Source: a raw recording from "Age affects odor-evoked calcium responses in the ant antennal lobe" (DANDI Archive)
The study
The authors image calcium in the antennal lobe of living clonal raider ants (Ooceraea biroi) about two weeks or two months old, giving five general odorants, two alarm pheromones or paraffin oil solvent, to ask whether odour coding differs with age.

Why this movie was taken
It is one of many recordings in that collection, not chosen for what it shows: a 15-day-old worker given 3% 4-methyl-3-heptanone (alarm pheromone), triggered from 2.4 to 7.4 s. Clonal line B carries ie1-DsRed, ObirOrco-QF2 and 15xQUAS-GCaMP6s; GCaMP6s reports calcium in Orco-positive olfactory sensory axons in the glomeruli. Right lobe; up is lateral, right is anterior (the picture may be rotated or mirrored). Two-photon; top row, mean of 4 planes 25-70 µm deep; bottom row, 85-130 µm. Left: fluorescence. Right: dF/F against the first 3 volumes (dark grey no change, brighter a rise, black -25% or lower). 40 volumes, 1.21 s apart, 0 to 47.18 s; 0.385 µm per pixel. Only 8 of 33 planes are used, so glomeruli elsewhere are missed. Planes were aligned in x and y only: depth shifts can cause flicker or lobe-wide mottling, and bleaching slow dimming.

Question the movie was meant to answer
Does calcium in the glomeruli change around the odour period, and if so where, when and in which direction?

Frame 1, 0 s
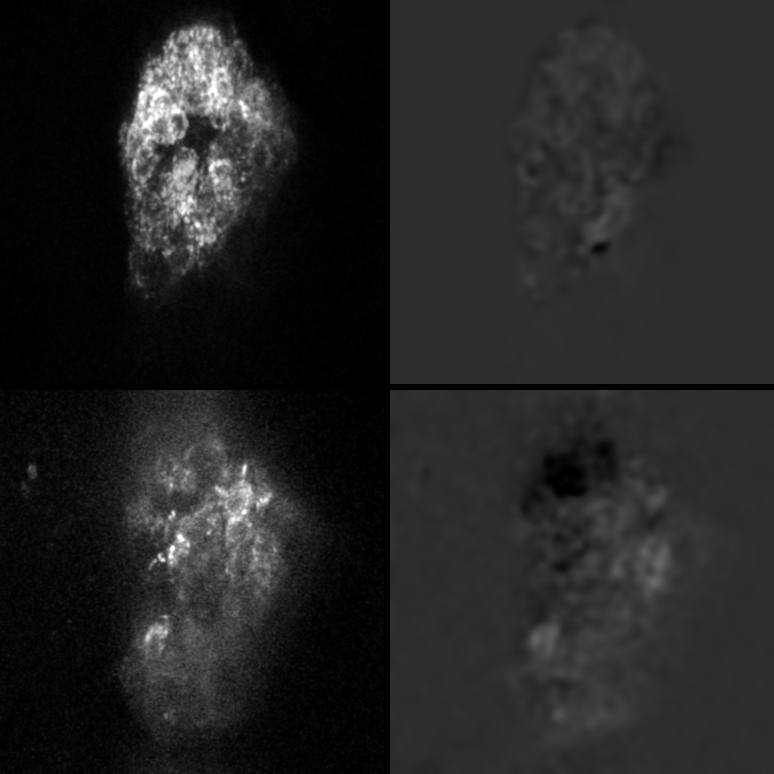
The antennal lobe is the ant's first odour-processing centre. Each olfactory sensory neuron in the antenna typically makes one odorant receptor, which works with the co-receptor Orco, and axons sharing a receptor converge on the same glomerulus. There they excite projection neurons and local interneurons, neither of which is labelled here. When odour opens the receptor channels, spikes reach the axon terminals and calcium enters, so GCaMP6s brightens and reports the sensory input. In earlier raider ant work, alarm pheromones including 4-methyl-3-heptanone activated only a few of roughly 500 glomeruli; this trial probes that input in a young worker.

The trigger is still 2.4 s away, so the lobe is in its pre-odour state. Resting GCaMP6s outlines packed glomeruli in the shallow planes, several with bright rims where axon terminals probably concentrate, around a dark core likely filled by unlabelled neurites. Deeper, bright strands are probably sensory axon bundles.

The shallow glomeruli sit near baseline, but the deep lateral region is well below it while anterior and posterior-medial patches are slightly above. Because the reference averages the first three volumes, this means that lateral signal is higher in at least one of the next two, the third coinciding with the trigger. Spontaneous activity, a depth shift or very early odour input could explain that.

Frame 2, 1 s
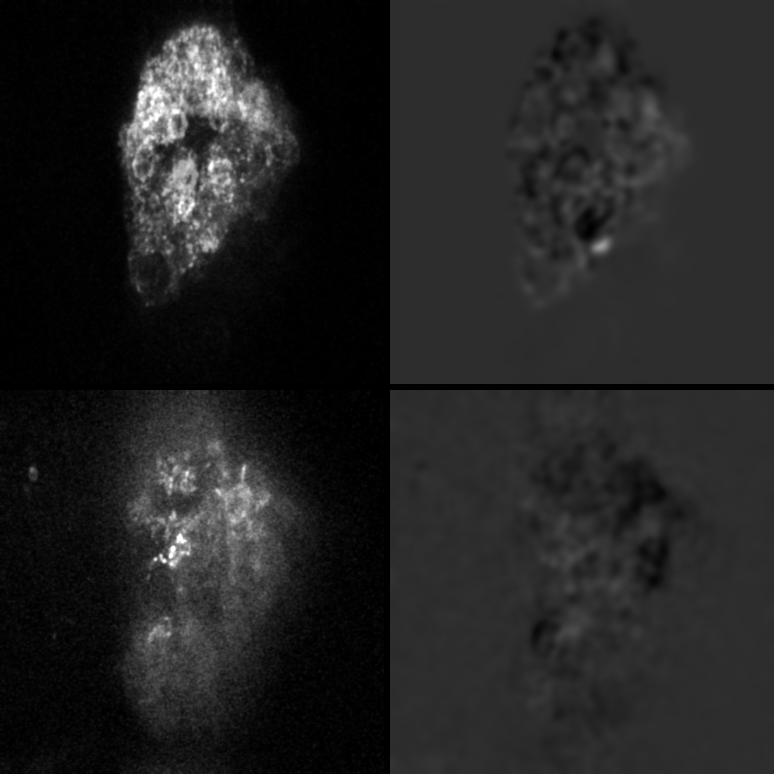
The sensory terminals are still without odour, as the trigger is about 1.2 s away, and the lobe has probably moved slightly in depth rather than changed its calcium. Resting GCaMP6s now outlines different anatomy: a large rounded glomerulus sharpens at the shallow posterior-medial tip, while deeper a lateral ring-shaped glomerulus fades and a cluster of bright puncta comes up beside it. Real calcium entry should brighten a glomerulus without redrawing its outline. The living brain can shift with haemolymph pumping or muscle contraction, which probably explains this, though spontaneous firing could add to it.

The signs also flip: the deep anterior and posterior-medial patches drop from above baseline to below, and a small shallow spot at the medial edge goes from dark to bright beside a new dark patch. The deep lateral region recovers most of its deficit but remains slightly low, so its reference must be raised mainly by the third volume, at the trigger.

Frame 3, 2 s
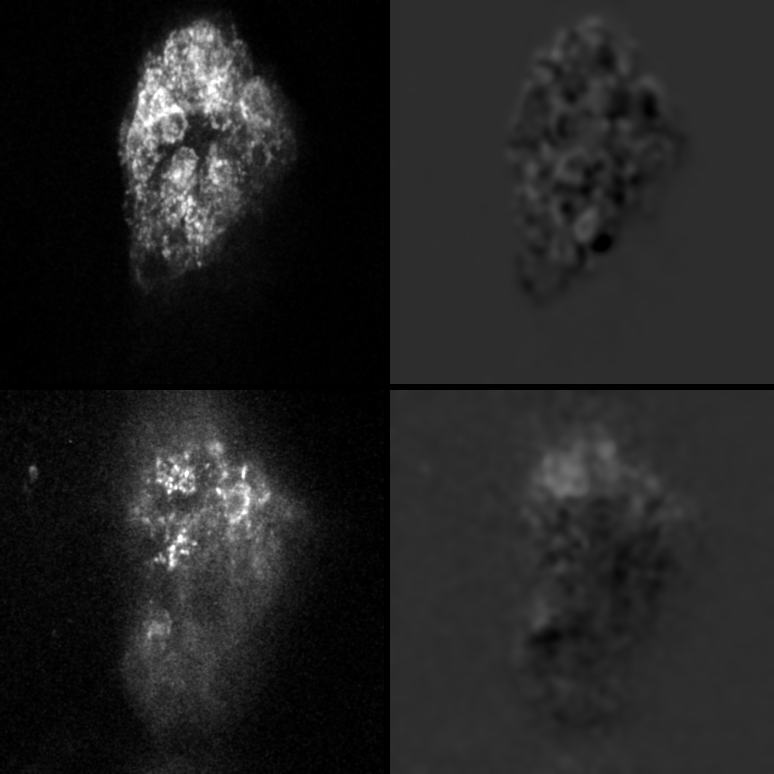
The sensory axons have only just reached the trigger, and the lobe still looks dominated by movement in depth, although one deep lateral group of terminals may be gaining calcium. That region rises from slightly below baseline to clearly above it, confirming that this volume raised its own reference and that dF/F understates the rise. Its punctate glomerulus brightens in roughly the same place, as terminals receiving spikes would.

Odour needs time to reach the antenna, so spontaneous firing or a depth shift is more likely than a pheromone response, though planes scanned late in this volume could catch very early input. A shift is plainly occurring: the rounded posterior-medial glomerulus fades in the shallow planes, the small medial-edge spot flips from bright to dark while its neighbour does the reverse, and a deep anterior ring sharpens. Only a lateral rise that persists through the odour period, with its outline stable, would point to odour-driven calcium.

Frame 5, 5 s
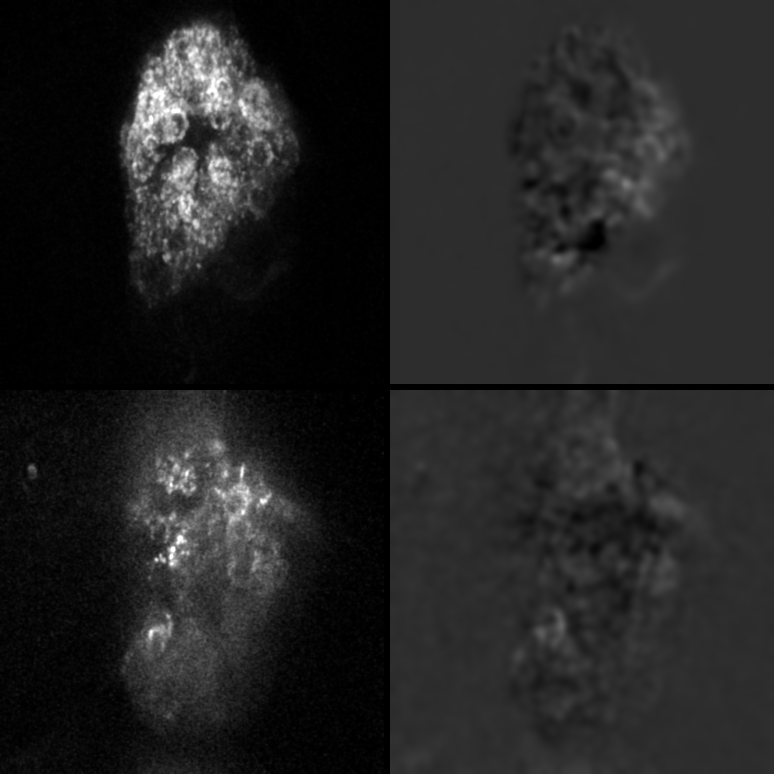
The sensory axons are now about 2.4 s into the pheromone pulse, yet no glomerulus shows a convincing odour response, and the lobe is probably tilting or shifting in depth. The deep lateral terminals fail the persistence test: their GCaMP6s signal weakens at about 4 s and is nearly back to baseline by 5 s while odour is still on, so spontaneous firing or movement explains it better.

The candidate is now the anterior side, where shallow glomeruli and two deep patches rise from about 4 s and remain above baseline. Sensory input could do this, but new ring-shaped glomeruli also come into view there, a faint curved strand appears beyond the lobe's medial edge, and a deep posterior-medial arc sharpens. Calcium entry alone would not bring so much new anatomy into view at once. The rise also spans several neighbouring glomeruli, unlike the sparse pheromone activation reported earlier, though a small response could be hidden within it.

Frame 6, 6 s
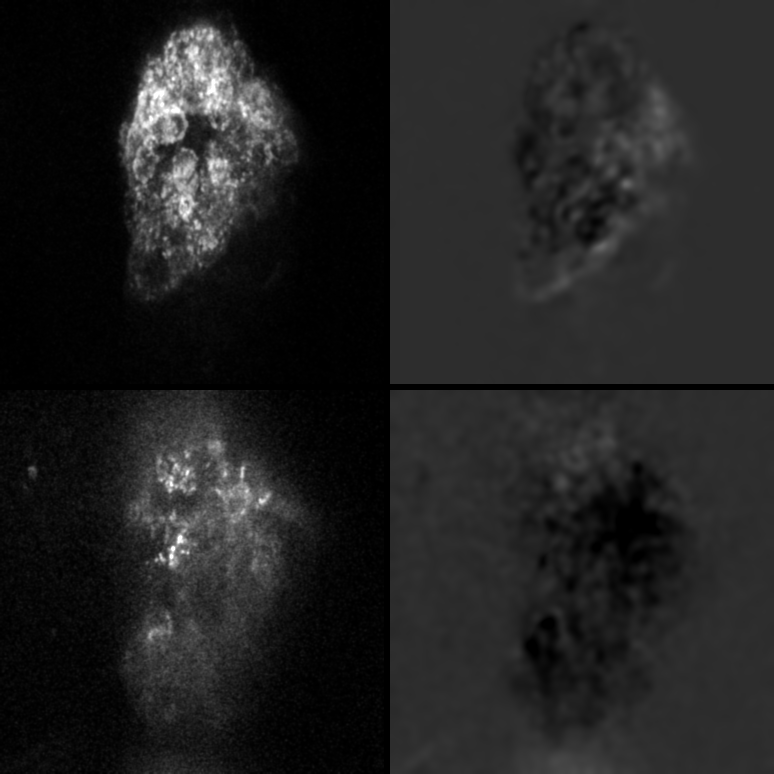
The sensory axons are about 3.7 s into the pheromone pulse, and the lobe has probably shifted in depth again rather than responded. The deep terminals lose signal within one volume, most strongly on the anterior side, where the two patches that rose at 5 s now fall to or below baseline, and in the posterior-medial arc, which dims and loses its outline. Bleaching is too slow for this. Inhibition of the terminals by local interneurons could lower calcium broadly, but it would not also remove the shallow anterior-medial rings and the strand beyond the medial edge, or brighten a thin line along the shallow medial border, as a moving tissue edge would.

The deep anterior half of the 5 s candidate therefore fails. Only the shallow anterior margin stays above baseline, and its rise is still diffuse, with its strongest part now more lateral. Odour-driven calcium there remains possible but unproven.

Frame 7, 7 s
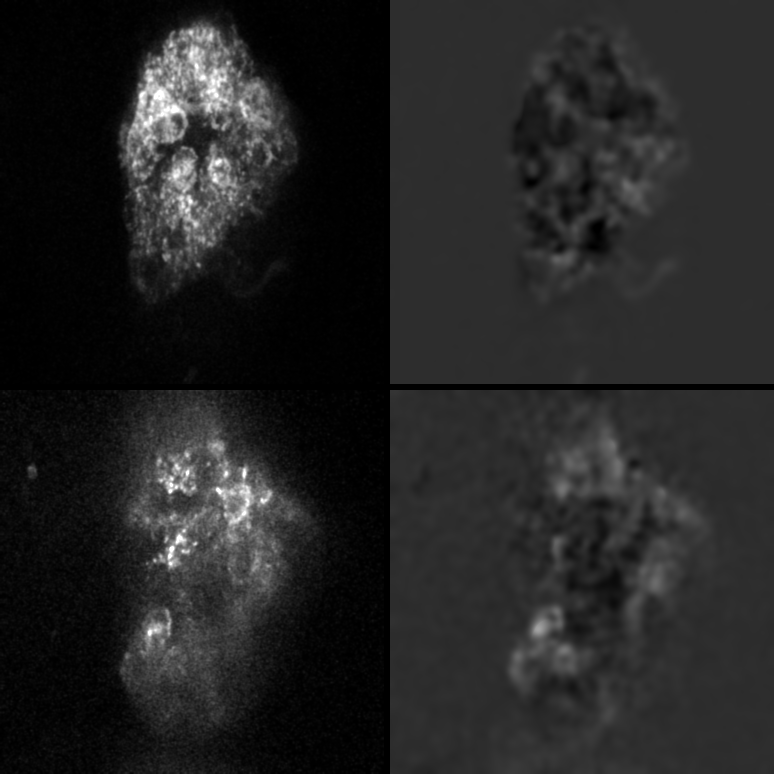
The sensory axons are about 4.9 s into the pheromone pulse, which is just ending, and the lobe appears to have swung back toward its 5 s position in depth while one small group of posterior terminals may be starting to respond. Structures lost at 6 s return together: the deep posterior-medial arc brightens and regains its outline, a deep anterior ring sharpens, and the curved strand reappears beyond the medial edge, while the bright shallow medial border disappears. One back-and-forth movement explains these opposite changes better than separate calcium events, and it weakens local inhibition as the cause of the 6 s dimming.

The posterior-medial arc also sharpened at 5 s and went dark at 6 s, so it mostly tracks the movement. A smaller patch medial to it, on the lobe's posterior edge, does not: it was near baseline at 5 s and about 20% below at 6 s, and is now roughly 70-90% above, although the shallow anatomy closely matches 5 s. Odour-driven calcium in the terminals of one glomerulus is therefore plausible there, but a single volume cannot show that it lasts.

The shallow anterior candidate weakens, because its lateral part falls to or below baseline and only a mild, patchy rise remains further medially.

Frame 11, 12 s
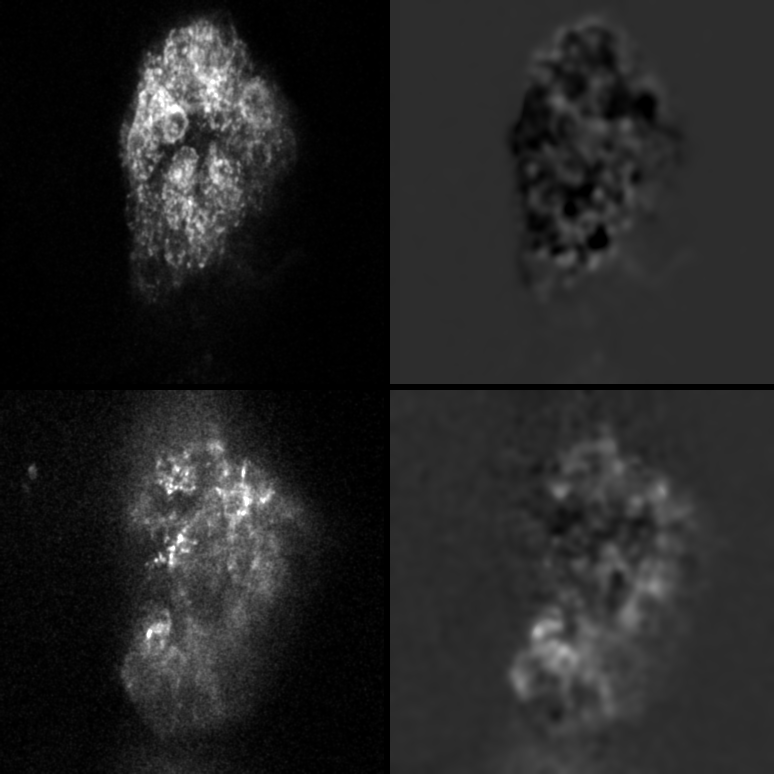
The small patch of sensory terminals on the lobe's posterior edge is now the best candidate for a pheromone response, nearly 5 s after the trigger ended, although the lobe is also shifting in depth. Its GCaMP6s signal stays about 45-65% above baseline at 8-10 s and climbs past 100% by 12 s, more than the tissue around it, which rises by less than half. Lingering odour could keep these axons firing after the trigger; in two other young workers given the same pheromone, one compact deep posterior glomerulus also brightens late in the pulse and stays bright for over 10 s. Whether it is the same glomerulus is unknown.

Movement still shapes the wider lobe. Shallow GCaMP6s falls further, with an anterior-lateral glomerulus now strongly below baseline, while much of the deep posterior-medial and anterior tissue rises. If the lobe moved away from the objective, deep planes would now sample brighter tissue that had lain above them. Bleaching may add to the shallow loss, but cannot raise the deep signal.

The larger posterior-medial arc drops almost to baseline at 8 s, then rises by 10 s and stays up, but it gains a second loop, so its anatomy is being redrawn. A deep anterior patch peaks at 11 s and has already weakened, so it could be spontaneous firing or movement.

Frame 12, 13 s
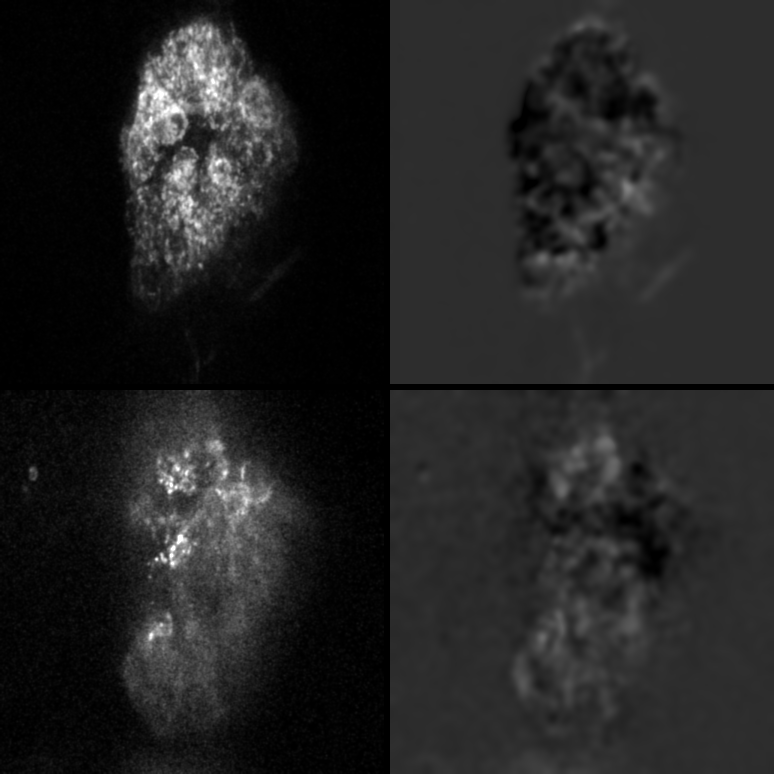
The lobe has probably moved in depth again, about 6 s after the pheromone trigger ended, and this cuts into the candidate response without abolishing it. The see-saw between depths partly reverses: shallow anterior-medial glomeruli rise above baseline, while the deep anterior side falls from bright to strongly dark within one volume. Anatomy changes with it. The strand beyond the medial edge stands out again, now straight, a medial fibre shows a branch, and the posterior-medial tip regains its rounded outline. Spikes in sensory axons would not do that.

The posterior-medial arc loses most of its rise as its bright core fades, so movement likely dominates there. The posterior-edge patch drops with it, from over 100% to about 40% above baseline, but that is still well above its near-baseline level at 5 s, when the lobe lay at a similar depth. A response that is decaying, or one partly carried out of the sampled planes, would both fit.

The deep lateral terminals are mildly above baseline, with puncta standing out more clearly; spontaneous firing could contribute.

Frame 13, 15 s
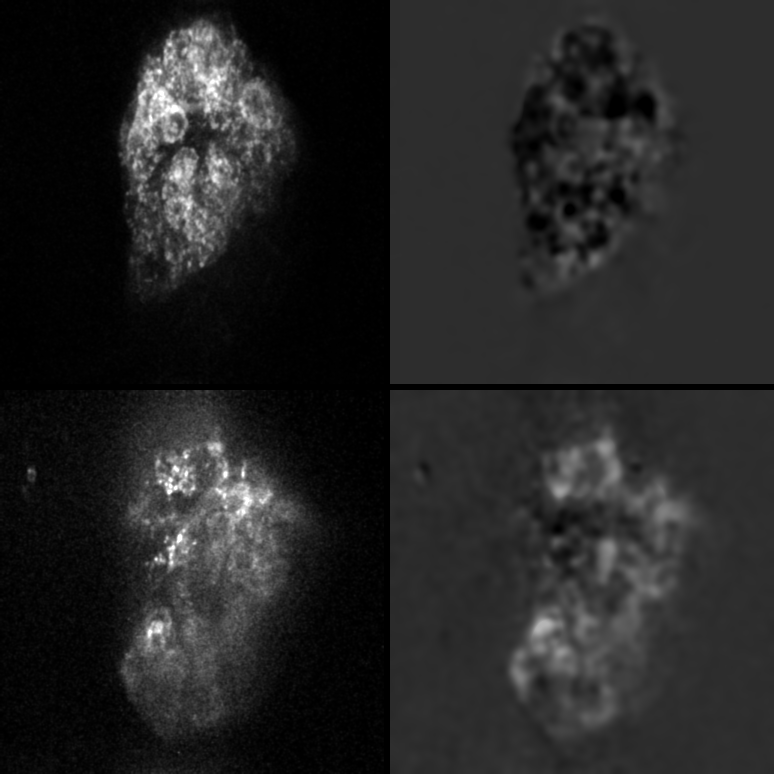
The lobe has probably swung back toward its 12 s depth, about 7 s after the pheromone trigger ended, because the sensory axons' GCaMP6s signal again falls in the shallow anterior-medial glomeruli while it rises deep. The deep anterior terminals flip from strongly dark to above baseline within one volume, and fine structure appears among them. At the same time the strand, the thin medial fibre and the rounded posterior-medial tip all fade from the shallow planes, which calcium entry could not cause.

The posterior-edge patch rebounds to about 120-130% above baseline, its highest so far. Its dip at 13 s was therefore mostly movement and not decay, and the signal seems to have been sustained since 7 s. That fits a lasting odour response in one glomerulus, though the return of the right depth evidently adds to its brightness. The neighbouring arc rebounds as well, but follows the movement more closely.

The deep lateral terminals keep much the same outline through the flip and brighten modestly, so spontaneous firing or a late calcium rise is possible. However, they rose before odour too, and the tissue just medial to them stays dark, so an odour response there remains unproven.

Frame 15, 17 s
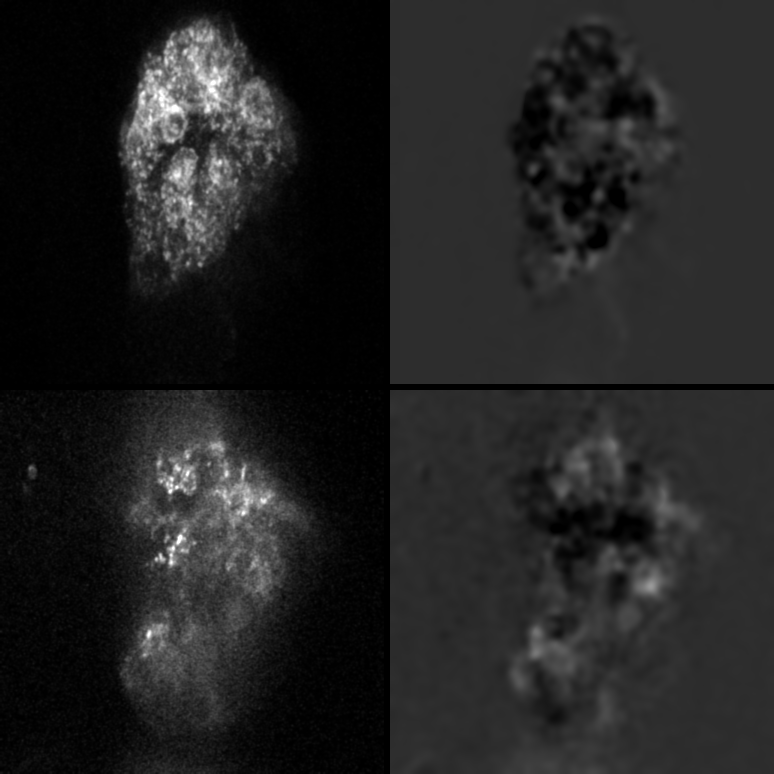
The posterior-edge terminals keep a raised signal more than 9 s after the pheromone trigger ended, but it is now falling, while the lobe drifts to yet another depth. Their GCaMP6s signal drops to about 60-80% above baseline at 16-17 s, still several times the rise in most surrounding tissue. Fading sensory input could dim terminals this gradually, but a changing slice probably contributes: the larger posterior-medial cap fades over the same two volumes as its bright core shrinks to a streak, and a thin fibre farther beyond the medial edge reappears at 16 s and stays faintly visible.

Shallow glomeruli stay mostly below baseline instead of rebounding, so the lobe is probably tilting or deforming, and my simple see-saw is incomplete. A dark band medial to the lateral terminals deepens and spreads anteriorly; presynaptic inhibition is possible, but tissue leaving the planes is likelier. A small anterior patch rises at 17 s as a ring-like outline sharpens there, so it is a weak calcium candidate. The lateral rise also weakens and its puncta change pattern, which undercuts the late response I considered at 15 s.

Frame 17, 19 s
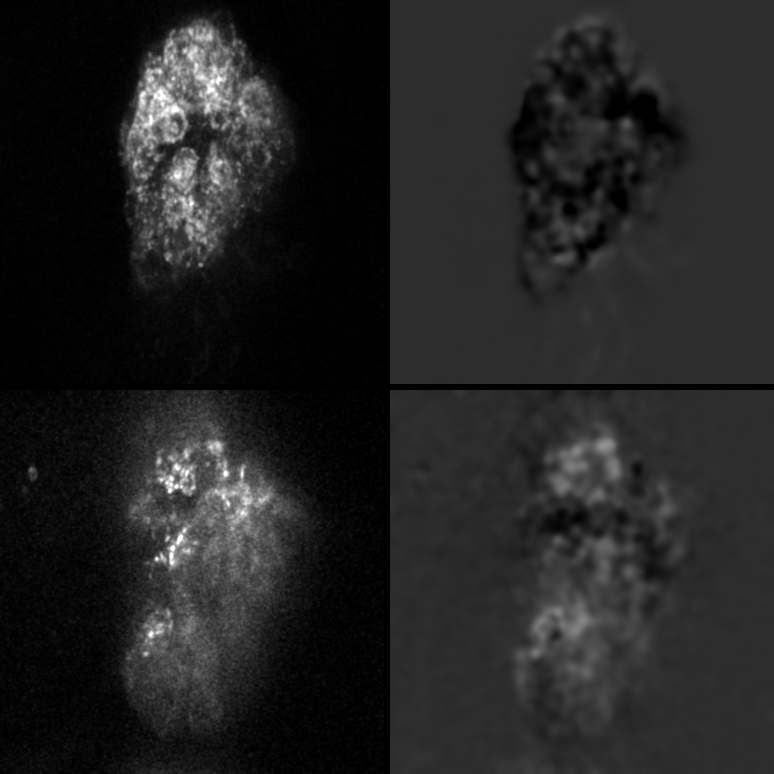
The posterior-edge terminals lose their raised signal about 11 s after the pheromone trigger ended, so the candidate response probably lasted from 7 to 17 s. Their GCaMP6s signal falls to about 15% above baseline at 18 s and recovers only to about 30% at 19 s, little more than the tissue around it. The neighbouring posterior-medial terminals dim at 18 s and then return as a bright rim around a dark spot, not the earlier streak, which points to a different slice through them more than renewed input. That the edge patch does not rebound with them suggests that its calcium really has dropped, although a loss of the right depth is not excluded.

The deep lateral terminals now brighten gradually over two volumes with their puncta in much the same layout. That partly reverses my 17 s view that this signal was fading, but it comes so late that spontaneous firing or a slow depth drift is likelier than odour.

The anterior terminals fail as a candidate: their patch disappears within one volume and is slightly below baseline by 19 s, as the ring-like outline dissolves into diffuse streaks. Shallow glomeruli along the anterior-lateral margin also turn strongly dark by 19 s, so the lobe has probably shifted in depth again.

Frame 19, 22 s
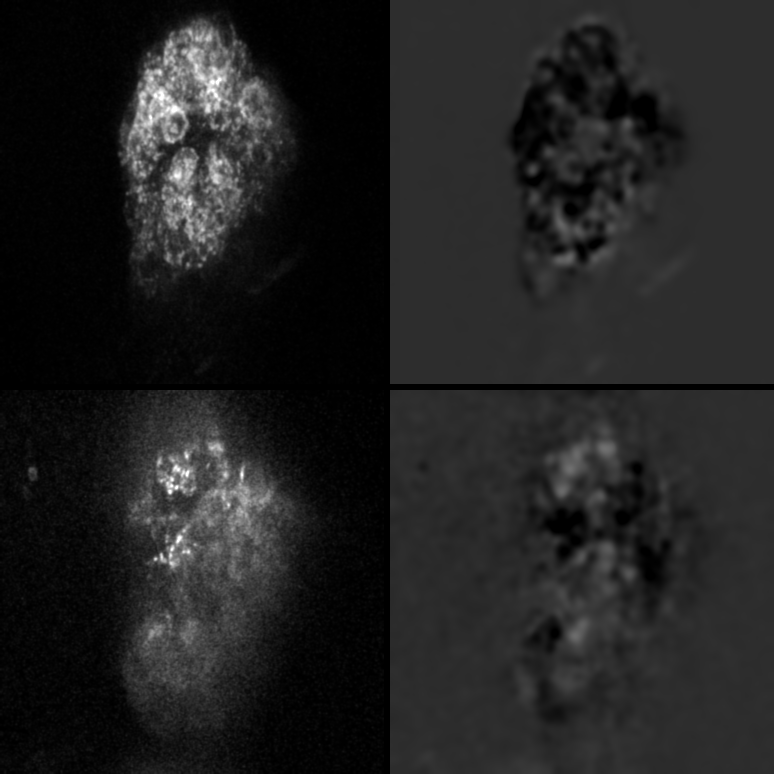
The lobe has probably shifted in depth again, about 14 s after the pheromone trigger ended, and its sensory terminals show no new odour-linked rise. The posterior-edge patch, the earlier candidate, is about 30% above baseline at 21 s and back at baseline by 22 s. The neighbouring posterior-medial terminals dim at 21 s, then their bright rim becomes a dark patch by 22 s, leaving one small raised spot beside it. Their bright puncta largely disappear from the GCaMP6s image, so that glomerulus has probably left the sampled planes. A straight strand also comes into view beyond the shallow medial edge, which odour-driven calcium could not explain.

The deep lateral terminals hold their rise at 21 s and weaken by 22 s, but their puncta keep a similar layout. Decaying spontaneous calcium is possible, yet much of the deep tissue drops in the same volume, so this decline does not separate calcium from movement. A shallow anterior-medial rise at 21 s is mostly gone one volume later, too brief and too closely tied to changing outlines to count as a response.

